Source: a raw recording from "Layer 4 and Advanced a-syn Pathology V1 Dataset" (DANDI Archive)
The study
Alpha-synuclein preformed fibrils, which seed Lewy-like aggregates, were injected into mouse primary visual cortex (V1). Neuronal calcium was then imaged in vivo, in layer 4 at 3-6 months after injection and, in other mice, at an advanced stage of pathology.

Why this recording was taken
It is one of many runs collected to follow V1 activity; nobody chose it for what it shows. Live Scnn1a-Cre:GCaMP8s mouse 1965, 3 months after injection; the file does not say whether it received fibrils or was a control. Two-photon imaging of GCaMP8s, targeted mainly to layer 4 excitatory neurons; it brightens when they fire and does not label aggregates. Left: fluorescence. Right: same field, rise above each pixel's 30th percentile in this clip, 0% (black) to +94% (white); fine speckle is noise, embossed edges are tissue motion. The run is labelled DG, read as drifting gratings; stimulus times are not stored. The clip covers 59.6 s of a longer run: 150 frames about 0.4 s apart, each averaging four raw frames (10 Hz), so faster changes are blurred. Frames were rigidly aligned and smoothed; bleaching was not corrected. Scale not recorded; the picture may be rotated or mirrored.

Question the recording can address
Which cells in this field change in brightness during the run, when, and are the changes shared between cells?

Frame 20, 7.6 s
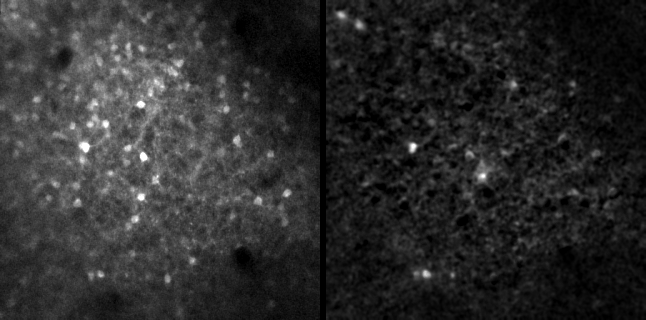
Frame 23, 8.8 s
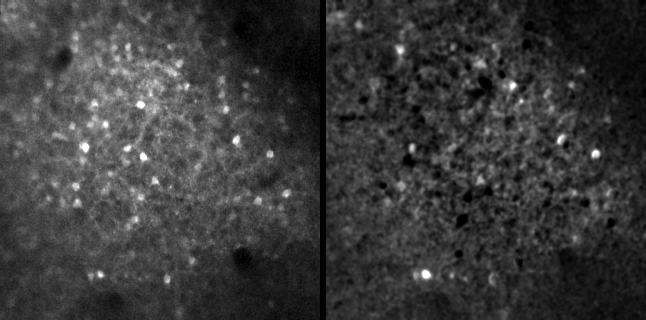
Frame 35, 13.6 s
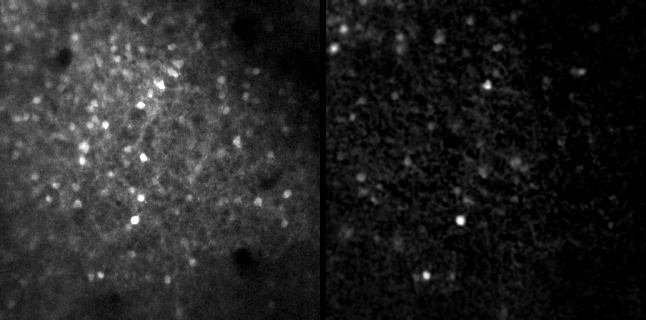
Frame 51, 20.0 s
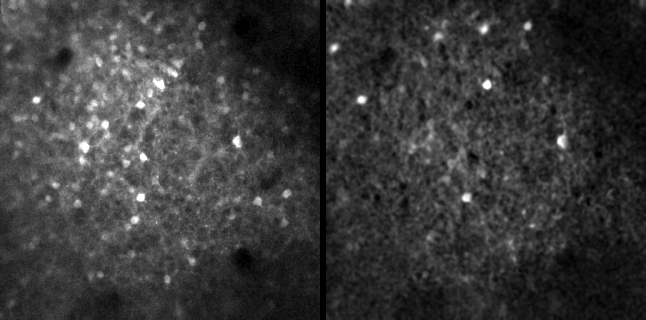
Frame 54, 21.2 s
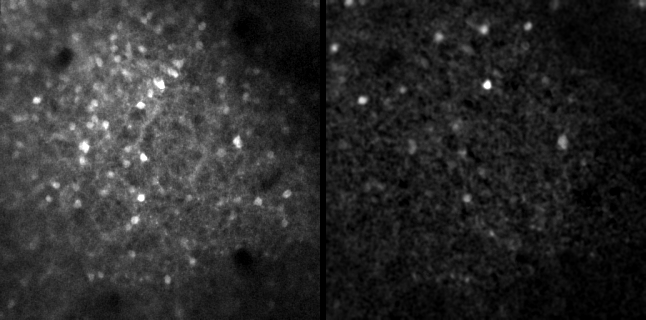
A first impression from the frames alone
One neuron is raised in all three tissue-displacement epochs and outlasts each one. A soma at one fixed place is raised from about 6.4-6.8 s to 16.8 s, from about 30.8 to 35.6 s, and from about 50.8 s to the late 50s. It is nearly absent from the map at about 20-28 s and 37-49 s, apart from a faint trace near 41.6 s. The notes describe it separately (the neuron beside the vessel, then a 'more peripheral neuron' at 16.8 s) and do not link all three epochs. Pure focus explains it poorly: it stays strong at 13.6-16.8 s and 34.0-34.4 s, when resting somata are back in place. If the displacements reflect running or arousal, this could be a state-modulated neuron whose activity continues for seconds afterwards. Running is known to modulate V1 activity, but no behaviour is shown here. Faint cell-sized dark spots are already visible at 6.8 s, so its onset cannot be said to precede movement.

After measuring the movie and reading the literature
A visual-cortex neuron stays bright after brain movement
In one live mouse recording, a single visual-cortex neuron brightens around the start of each of three bouts of tissue movement and stays raised for seconds as the tissue settles, which would fit a cell linked to running or alertness, though neither was recorded.

What cannot be tested comes first: no wheel, pupil, stimulus log, z-stack or treatment record exists here. Running or arousal as the cause, and firing as the source of the tail, are inferences.

What is seen: three times, near 6-13, 30-34 and 48-57 s, tissue texture stops matching its resting pattern, even with cell bodies masked out. One soma at (100,275) is raised in 3 of 3 epochs, from about 30-45 units at rest to 171, 134 and 181. It stays raised as the tissue settles. In frames matched equally well to rest (0.972 before, 0.971 after, epochs 1-2) it averages 37 before and 103 after, without overlap, while the soma beside it has recovered. Against the three resting frames most similar in structure it is 110 vs 41 and 83 vs 45. The third tail (85 vs 36) is cut by the clip end before registration fully recovers.

It is not alone. Of 152 detected somata, 17 rise in all three epochs (0.59 expected by circular shift) and 2 also stay up after all three (0.01 expected). The windows were chosen after seeing the data.

Focus alone does not account for it. Same-frame displacement explains 33-40% of variance; a 3 s memory of displacement 68%. Structural components, fitted on the other epochs, predict the soma with R2 0.45 at best and leave 14-17 s under-predicted (74 vs 110). Yet they come close at 34-36 s (73 vs 83), so a contribution from focus remains.

Other results also weaken the story. Onset order depends on threshold: displacement clearly leads in only 1 of 3 epochs. The soma's decays, 2.4 and 2.9 s, are slow, but about a quarter of the field's cells are as slow. A fresh rise at 15.6-16 s coincides with a field-wide rise, so part of the outlasting may be visual. A bump at 40-41.6 s has no clear epoch. The field's 4 s rhythm suggests a grating clock, but this cell follows it weakly.

Averaging limits timing to 0.4 s; it cannot create a tail of seconds. The excerpt is 60 s of 150 s.

Movement-integrating somata exceed chance in 2 of 5 other movies, and persistence was not tested there. This neuron could not be found again.

The nearest paper opened, PMC5030095, already shows running-linked activity in V1 layer 4. What remains new is one cell whose rise outlasts tissue displacement, without behaviour to interpret it. A known kind of effect, scored low.

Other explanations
1. Axial focus shift as main cause: about 10%. For: displacement is real; structural components predict part of the trace, including most of 34-36 s; fitted spot width changes between faint and bright frames. Against: excess over matched frames; neighbour recovers; the soma dims rather than brightens just before the rise (31 to 22 and 36 to 28 in epochs 1 and 3; 50 to 39 in epoch 2). A lasting small depth offset is untested without a z-stack. 
2. Mainly a grating response falling in the epochs by chance: about 15%. For: a 4 s component in field brightness; the 15.6-16 s rise matches a field rise. Against: the soma's main power is at 20 s and 4 s folding spans only 68-86; field responses at 19-27 s and 43-47 s bring no clear rise. Decisive test (stimulus log) not possible. 
3. Slow indicator or calcium clearance for the passive tail: about 40%, compatible with the main reading. For: smooth decays of 2.4-2.9 s. Against: new rises at 15.6 and 33.2 s and 47 of 98 fitted cells decay in under 1 s. 
4. Fibril-related hyperactivity: cannot be judged; treatment unknown.

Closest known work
Nearest: PMC5030095 (opened, matched passages): excitatory neurons in layers 2/3 and 4 of mouse V1 imaged with treadmill speed, in darkness and with gratings; layer 4 locomotion responses did not differ from layer 2/3. Same area, layer and method; it has behaviour; persistence after tissue settling was not seen in the passages read. What is left as new: one cell outlasting tissue displacement, without behaviour, so little. 
PMC11289260 (opened, passages): locomotion makes V1 responses less transient and more sustained; shorter times, spiking units. 
PMC5883328 (opened, passages): V1 membrane potential predicted by temporally filtering running speed; population signal, with later hyperpolarisation. 
PMC7318612 (opened, passages): axial motion during running confounds V1 two-photon signals; mainly boutons. 
PMC8643497 (opened, passages): striatal fibril seeding raises activity and whisking responses in somatosensory layer 2/3, calcium decay unchanged; other area and layer. 
PMC10060165 (opened, passages): jGCaMP8s, described as the slow-decay member of its family. 
PMC5289925 (not opened, abstract only): most V1 neurons show stable, distinct locomotion modulation.

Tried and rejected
Focus: tested by matched registration, neighbour, soma-masked texture, best-matched rest frames and held-out structural prediction; not sufficient, not wholly excluded. Onset order: first appeared as displacement leading in all three epochs; a threshold check weakened this to one clear epoch. Pre-rise dip: the third is 36 to 28, smaller than it looks against a baseline of 45 that was already declining. Saturation and field brightness not responsible (field alone R2 0.23). Same neuron elsewhere: rec_16239376 aligns modestly (0.39 vs 0.21-0.25 in unmatched movies) without a convincing counterpart; rec_16239366 did not align (0.25). Averaging four raw frames limits timing to 0.4 s and could blur onset order, but cannot make a 3-4 s tail. Rigid alignment and smoothing leave depth shifts uncorrected. The excerpt is 60 s of 150 s, so three epochs may be unrepresentative and the third tail is cut. The right-panel baseline was not used for measurement. Cell counts use an automatic detector and may include neuropil pieces. One script failed and was rerun.

